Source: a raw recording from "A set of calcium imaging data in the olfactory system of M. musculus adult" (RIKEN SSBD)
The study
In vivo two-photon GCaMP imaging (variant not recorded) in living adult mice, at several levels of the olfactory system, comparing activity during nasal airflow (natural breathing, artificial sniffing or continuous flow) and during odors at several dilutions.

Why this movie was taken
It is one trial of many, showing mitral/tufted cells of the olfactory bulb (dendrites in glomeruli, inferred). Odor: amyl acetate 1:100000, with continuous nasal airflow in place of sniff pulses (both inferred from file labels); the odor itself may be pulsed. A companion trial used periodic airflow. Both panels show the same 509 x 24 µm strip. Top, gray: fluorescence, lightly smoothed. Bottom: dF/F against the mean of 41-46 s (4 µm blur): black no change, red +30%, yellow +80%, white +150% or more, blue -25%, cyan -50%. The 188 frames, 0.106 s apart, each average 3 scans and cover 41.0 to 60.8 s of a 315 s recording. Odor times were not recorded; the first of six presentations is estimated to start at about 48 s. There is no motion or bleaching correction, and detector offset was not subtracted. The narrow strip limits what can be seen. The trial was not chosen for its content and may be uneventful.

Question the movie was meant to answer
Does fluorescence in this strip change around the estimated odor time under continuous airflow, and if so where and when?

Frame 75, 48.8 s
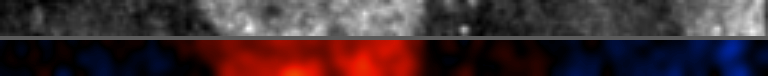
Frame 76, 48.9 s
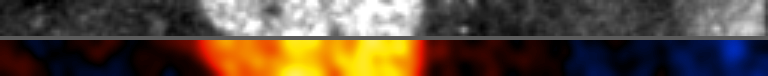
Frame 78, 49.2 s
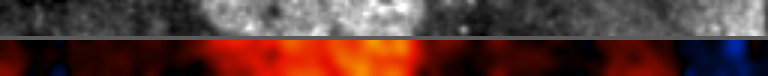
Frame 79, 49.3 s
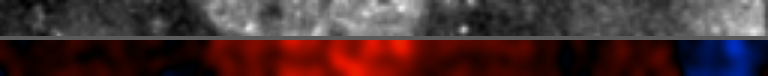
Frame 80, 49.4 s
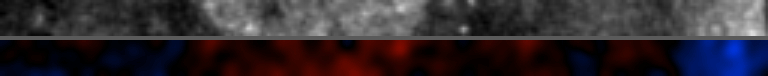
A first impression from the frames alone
Two bursts 0.7-0.8 s apart under supposedly steady flow, at almost the same times as in the periodic-flow companion trial. Frames: the central dendrites peak at about 67% (48.9 s), fall to about 6-7%, peak again at about 27% (49.7 s) and reach zero by 50.0 s. The background infers steady flow, so no sniff is available to split the response. The notes put the companion trial's peaks at 49.0 and 49.8 s, an interval slightly longer than its inferred 0.6 s sniff cycle. Inference: if the interval does not depend on the airflow pattern, its clock may be the odor valve or vapor plume, residual breathing, or a glomerular circuit cycle of excitation, feedback inhibition and re-excitation. The second-to-first ratio is about 0.40 here against about 0.66 with periodic flow (74/112), so steady flow may weaken the second volley through receptor adaptation or presynaptic inhibition. Each flow condition is represented by one presentation.

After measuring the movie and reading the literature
Two odor bursts under steady airflow, seen once
In the one odor presentation we could see under supposedly steady nasal airflow, one region of a mouse's smell centre lit up twice about 0.68 seconds apart, most simply because the odor itself arrived in pulses, though leftover breathing or an echo inside the brain circuit could not be tested.

First, what could not be tested: odor waveform, nasal pressure and breathing were not recorded, the other five presentations are outside the excerpt, and the probable source paper could not be read. Cause is therefore inferred.

What is seen: in 1 of 1 continuous-flow presentations, mitral/tufted dendrites of one central territory lit up twice. Fluorescence rose to 64%, fell to 5%, rose to 26% and was at baseline by 50.0 s. The second rise is about 20 baseline standard deviations and appears in 32 of 33 tiles, which are not independent because the map is blurred. The left and gap regions show it only at 2.5-2.9 SD.

Could processing have made it? Averaging three scans cannot create a trough lasting several frames, but it limits timing: simulated sampling moves the interval by up to 0.035 s. The narrow strip hides neighbouring glomeruli. Uncorrected motion was too small. Offset scales amplitudes but not the second-to-first ratio.

The interval is 0.675 s, against 0.639 s in the periodic companion. These are not resolved from each other, so "almost the same times" holds, with the first half-rise 0.12 s earlier. But one trial per mode cannot show that the interval is independent of airflow: in the companion, sniffs at 0.598 s with an odor-induced advance could explain it. The weaker second volley (0.41 vs 0.63) is seen in the centre; the faint gap region goes the other way (0.62 vs 0.46), and the cause is untested.

Is there a hidden sniff? The companion's rhythm is found in 8 of 8 regions, before and after odor, and is 34 times smaller in the continuous centre (0.21 vs 7.06%). A free-frequency search found nothing in 15 of 16 region-windows. The exception goes against my reading: before the odor the right territory has a weak 0.673 s rhythm (p=0.017, uncorrected), almost the burst interval; it does not continue after the odor and does not survive correction. Residual breathing or uneven flow thus stays open (about 18%).

I favour pulsed or modulated odor (about 45%). Two bursts then rest, and similar clock times in both trials, fit; the 0.675 s interval is longer than 0.598 s pulses would give without a latency shift. A circuit cycle (about 18%), a flow transient (12%) and an offset response (7%) remain.

Nearest opened paper: PMC9145232, where mitral/tufted cells couple to 2 Hz odor pulses in 29 of 70 cell-odor pairs. Continuous airflow in rats gave no slow bulb rhythm (PMC3027679). What is left as new is only one double burst under flow labelled continuous. The file name suggests Fig. 7 or S7 of Iwata et al. 2017, known here only as a citation.

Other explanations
(1) Residual natural breathing or imperfectly steady flow with a period near 0.67 s (about 18%, raised). For: right territory, continuous trial, pre-odor: 1.49 Hz, period 0.673 s, 20% of variance, p=0.017 against AR(1) surrogates (band p=0.007), almost the burst interval. Against: not significant after correcting for 16 region-windows; after the odor the peak there moves to 1.21 Hz (p=0.18); no rhythm with p<0.05 in the other 7 regions, pre or post (band p=0.087 in c1 post); no clear motion rhythm. (2) Circuit or receptor cycle, excitation, inhibition, re-excitation (about 18%). For: no large standing rhythm in the centre; damped second volley. Against: no third volley; similar timing to the sniff-driven trial would be coincidence. (3) Flow or valve transient only during the odor (about 12%). For: mid-right has small peaks at 49.15 and 49.79 s and correlates 0.62 at 0.2 s lag. Against: that is only the 83rd percentile of other windows, and the right territory, strongest in sniff signal (19.8%), does not match (0.01). (4) Onset plus offset response to one pulse of about 0.7 s (about 7%): fits the two times; untested. (5) The companion's 0.598 s sniff leaking through: disfavoured, 0.21% against 7.06% in the centre. That fixed-frequency test does not exclude a rhythm at another or drifting period. (6) Imaging artefact: negligible. Weaker second volley: adaptation, presynaptic inhibition, weaker second pulse, missing mechanical drive or nonlinear GCaMP; none tested.

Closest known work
Nearest opened: PMC9145232 (passages): mouse M/T cells couple to 2 Hz odor pulses in 29/70 cell-odor pairs and to 20 Hz in 24/70, more than to constant odor in many. Same: M/T bursts timed by odor. Different: electrophysiology, natural breathing, known pulses. Left as new: only a dendritic calcium double burst, in one presentation, under flow labelled continuous, with unknown odor waveform. PMC3027679 (passages): in 27 trials in three rats, continuous nasal airflow induced no slow LFP rhythm; agrees with the quiet centre here; odor under continuous flow was not in the passages read. PMC7378796 (passages): sniff-locked GCaMP in sensory and M/T neurons under breathing. PMC13330860 (abstract, introduction, start of results): human bulb theta (2-8 Hz) aligned by a single sniff; LFP. PMC5179112 (passages): respiration-gated M/T excitation and inhibition. PMC12506969 (citation only). PMC6597857 (searched, only a reference-list hit). Not opened: PMC8127944 (abstract only).

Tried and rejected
Standing 0.598 s sniff rhythm: periodic trial as positive control, detected in 8 of 8 regions pre and post; continuous centre 0.21% vs 7.06%. Free-frequency search, new: 15 of 16 region-windows in the continuous trial p>0.05, one (right, pre) p=0.017, which speaks against my favoured reading and is kept as a rival. Interval difference between flow modes: withdrawn, within sampling error. My earlier claim that the 32 of 33 tiles are independent: withdrawn. Millisecond lags between parts: below frame resolution, withdrawn. Second-rise counts in left and gap: below 4 SD, although both match the burst shape better than all distant windows (0.83, 0.87), possibly blur or out-of-focus light. The gap's second/first ratio goes the other way (0.62 continuous, 0.46 periodic). Ratio by part in the continuous trial (0.36, 0.36, 0.42): small, not claimed. Motion, duplicates, clipping. PMC6596515 not available; no searches left.

